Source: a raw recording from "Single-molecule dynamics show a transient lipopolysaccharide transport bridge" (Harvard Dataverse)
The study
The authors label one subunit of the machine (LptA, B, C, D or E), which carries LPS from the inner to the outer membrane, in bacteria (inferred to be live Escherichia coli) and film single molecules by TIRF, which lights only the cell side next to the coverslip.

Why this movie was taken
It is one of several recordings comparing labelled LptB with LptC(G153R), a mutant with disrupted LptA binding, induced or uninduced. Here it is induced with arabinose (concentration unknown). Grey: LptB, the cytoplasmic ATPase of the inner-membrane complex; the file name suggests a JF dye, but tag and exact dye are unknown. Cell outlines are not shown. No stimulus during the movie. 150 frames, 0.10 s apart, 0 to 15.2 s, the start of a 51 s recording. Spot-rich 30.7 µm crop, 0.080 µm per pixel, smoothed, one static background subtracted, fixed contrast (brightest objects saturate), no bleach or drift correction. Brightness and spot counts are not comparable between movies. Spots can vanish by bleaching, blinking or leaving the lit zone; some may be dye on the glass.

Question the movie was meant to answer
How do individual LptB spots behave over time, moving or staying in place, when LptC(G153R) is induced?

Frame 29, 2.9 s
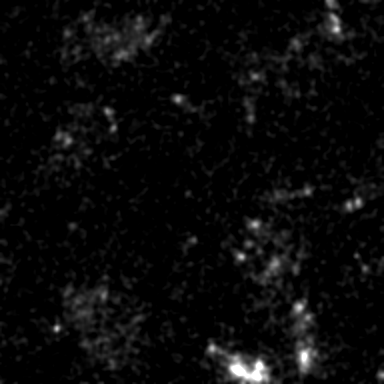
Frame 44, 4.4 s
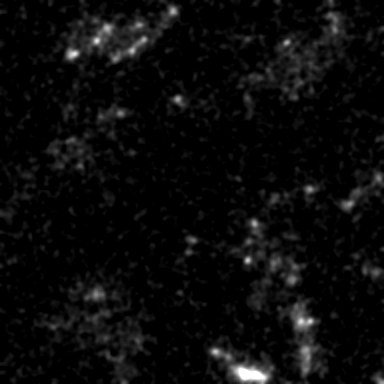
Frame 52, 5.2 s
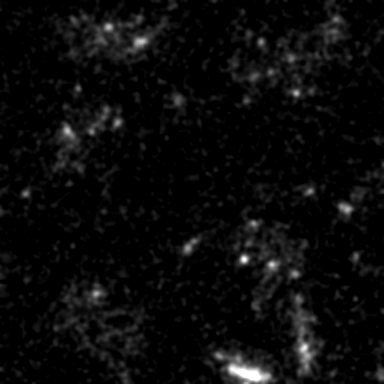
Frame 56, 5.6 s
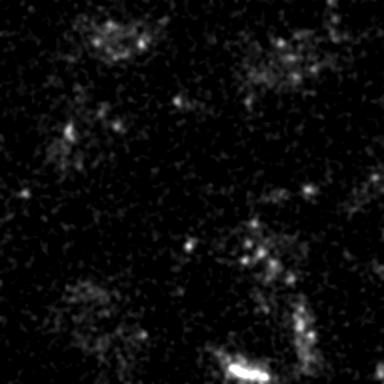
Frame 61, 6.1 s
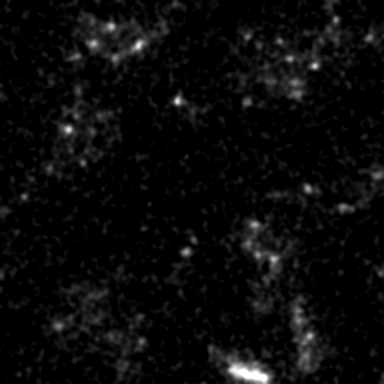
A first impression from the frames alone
A possible third mobility class: LptB that creeps, neither docked nor freely diffusing. Seen in sampled frames: a compact spot on the left side sits at nearly the same level at 2.9-5.6 s and again at 7.8-10.5 s. Its sideways position slides by roughly 0.7 µm between 7.8 and 9.9 s (at 7.8, 8.2, 8.7, 9.1, 9.5 and 9.9 s), after an out-and-back shift of similar size at 2.9-5.2 s. The upper-edge molecule stays within about 0.1 µm, so this is not stage drift. The notes read these as separate holds, shifts and replacements. Established: outer-membrane proteins barely diffuse, so a complete bridge should not slide this far in 2 s, while a free inner-membrane complex should go farther or blur. Inference: the LptB could be in a partly assembled complex, for example LptB2FGC carrying LptA without LptD/E, or held in a small domain. Exchange between neighbouring molecules is the main rival, because two sites about 1 µm apart were resolved near 9.2 s.

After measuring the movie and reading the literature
A creeping transporter spot fits ordinary membrane diffusion
A fluorescent spot that seemed to creep sideways in one bacterium really moves, but its speed lies within the range of other moving spots in the same movie, so it is not evidence for a new kind of LptB motion.

Two tests needed for a firm verdict are missing or unfavourable. The two-state fit over many cells did not clearly win: three states were preferred in 4 of 6 movies and in the induced pool, by more than my two-state simulations gave. And the source paper could not be opened.

LptB is the cytoplasmic ATPase of the inner-membrane complex that extracts lipopolysaccharide. In a complete bridge it should be nearly still; otherwise it should diffuse. The first reader saw a spot shift by about 0.7 um and proposed a creeping third class.

The movement is real in both episodes. A spot goes out and back over 1.1 um at 2.8-5.7 s. After a gap with no clear spot, a spot shifts 0.70 um sideways between frames 77 and 98. Two fixed spots within 3 um have flat displacement curves, which excludes drift and image processing as the cause. Identity across the gap, and through a close encounter near frame 88, is not shown.

This spot does not support a new class. Its two speeds, 0.084 and 0.035 um2/s, lie around the movie's mobile median of 0.044; the first is faster than 92% of mobile tracks. Similar tracks occur in 5 of 5 other movies, including both uninduced controls. One simulated speed scatters enough to cover both values, although that calibration also counted fragments and native spots. At this speed a molecule moves less than a spot width per exposure, so it need not blur (arithmetic), and directed drift is not significant. The nearest opened paper, PMC4276291, reports 0.05-0.40 um2/s for helix foci and 0.13 for TatA in E. coli. My tracker misses or underestimates fast molecules, so the ranking applies to trackable spots only.

Whether a third population exists is left open. In the induced fits the extra component sits at 0.02-0.04 um2/s; in uninduced fits it mainly splits the near-static end. But two of four induced movies do not favour it, and the main movie and induced pool improve again with four states. I read this as a spread of speeds, without proof. Composition is untested, as only LptB is labelled.

One side result: mobile LptB was slower in 4 of 4 induced than in 2 of 2 uninduced movies by track median, robust to threshold and isolation. The mean-MSD slope overlaps and median intervals of two movies overlap. Two controls cannot establish a cause.

Committed view: ordinary inner-membrane diffusion, about 75%.

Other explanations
Distinct partly assembled state (LptB2FGC-LptA) or small domain: not excluded for the population, ~12%; the BIC gains above speak for some heterogeneity, but main and pooled fits keep improving to four states, which fits a continuous spread or pooling of movies. Composition untested: only LptB is labelled.
Exchange between two fixed sites: <5% for episode 1 (continuous kymograph, growing MSD). For episode 2 a swap with the neighbour at frames 87-89 is possible, but each side moves at similar speed.
Stage drift: <1%.
Directed sliding: not shown, 1.7 SE, ~3%.
Whole-cell wobble: unlikely, ~5%; cell outlines are absent, and the nearest fixed spot may be on another cell.
Selection: tracks must be bright and last 8 frames, and fast D is underestimated (true 0.20 gives median 0.094), so the true mobile pool may be faster than 0.044 and contain faster molecules I missed. This weakens the comparison of ranks.

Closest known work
Nearest opened: PMC4276291 (matched passages): E. coli membrane proteins by FRAP and TIRF tracking, TatA-GFP 0.13 and helix foci 0.05-0.40 um2/s. Same organism, membrane, method and speed range; different proteins. What is left as new is only that an LptB spot falls in this range, which the source may already plot.
PMC10842706 (source, not opened): same recordings; moving versus staying LptB by design.
PMC5852019 (opened at passages): TolA takes on outer-membrane-like mobility when bridged by colicin E9; same principle, different machine.
PMC6120080 (opened at passages): 25 B. subtilis proteins fitted by a near-immobile and a mobile population; the listed mobile D there (e.g. EfeU 0.34-0.42) is faster than here.
PMC5147803 (opened at passages): TonB and FepA confined within 0.27 and 0.18 um radius; this LptB spot ranges over 1 um.
PMC8120034 (abstract only): three mobility fractions for SRP/FtsY, the middle one read as a transition state.

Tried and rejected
No tool calls remained for the re-check, so no new test was run. Corrected on re-check: distance of the second fixed spot (1.1, not 0.5 um), closest approach of the neighbour (~0.35 um, so a swap is possible), number of literature searches (seven; none returned an open Lpt tracking paper), and the summary sentence.
Gaussian tracking batch returned nothing; replaced by centroid tracking. A single-spot follower jumped to the neighbour; its D 0.107 is discarded.
Not done: remaining 36 s of the recording, labelled LptA/LptC/LptD, cell-by-cell fits, bleach-step test, and a simulation with continuously spread D.

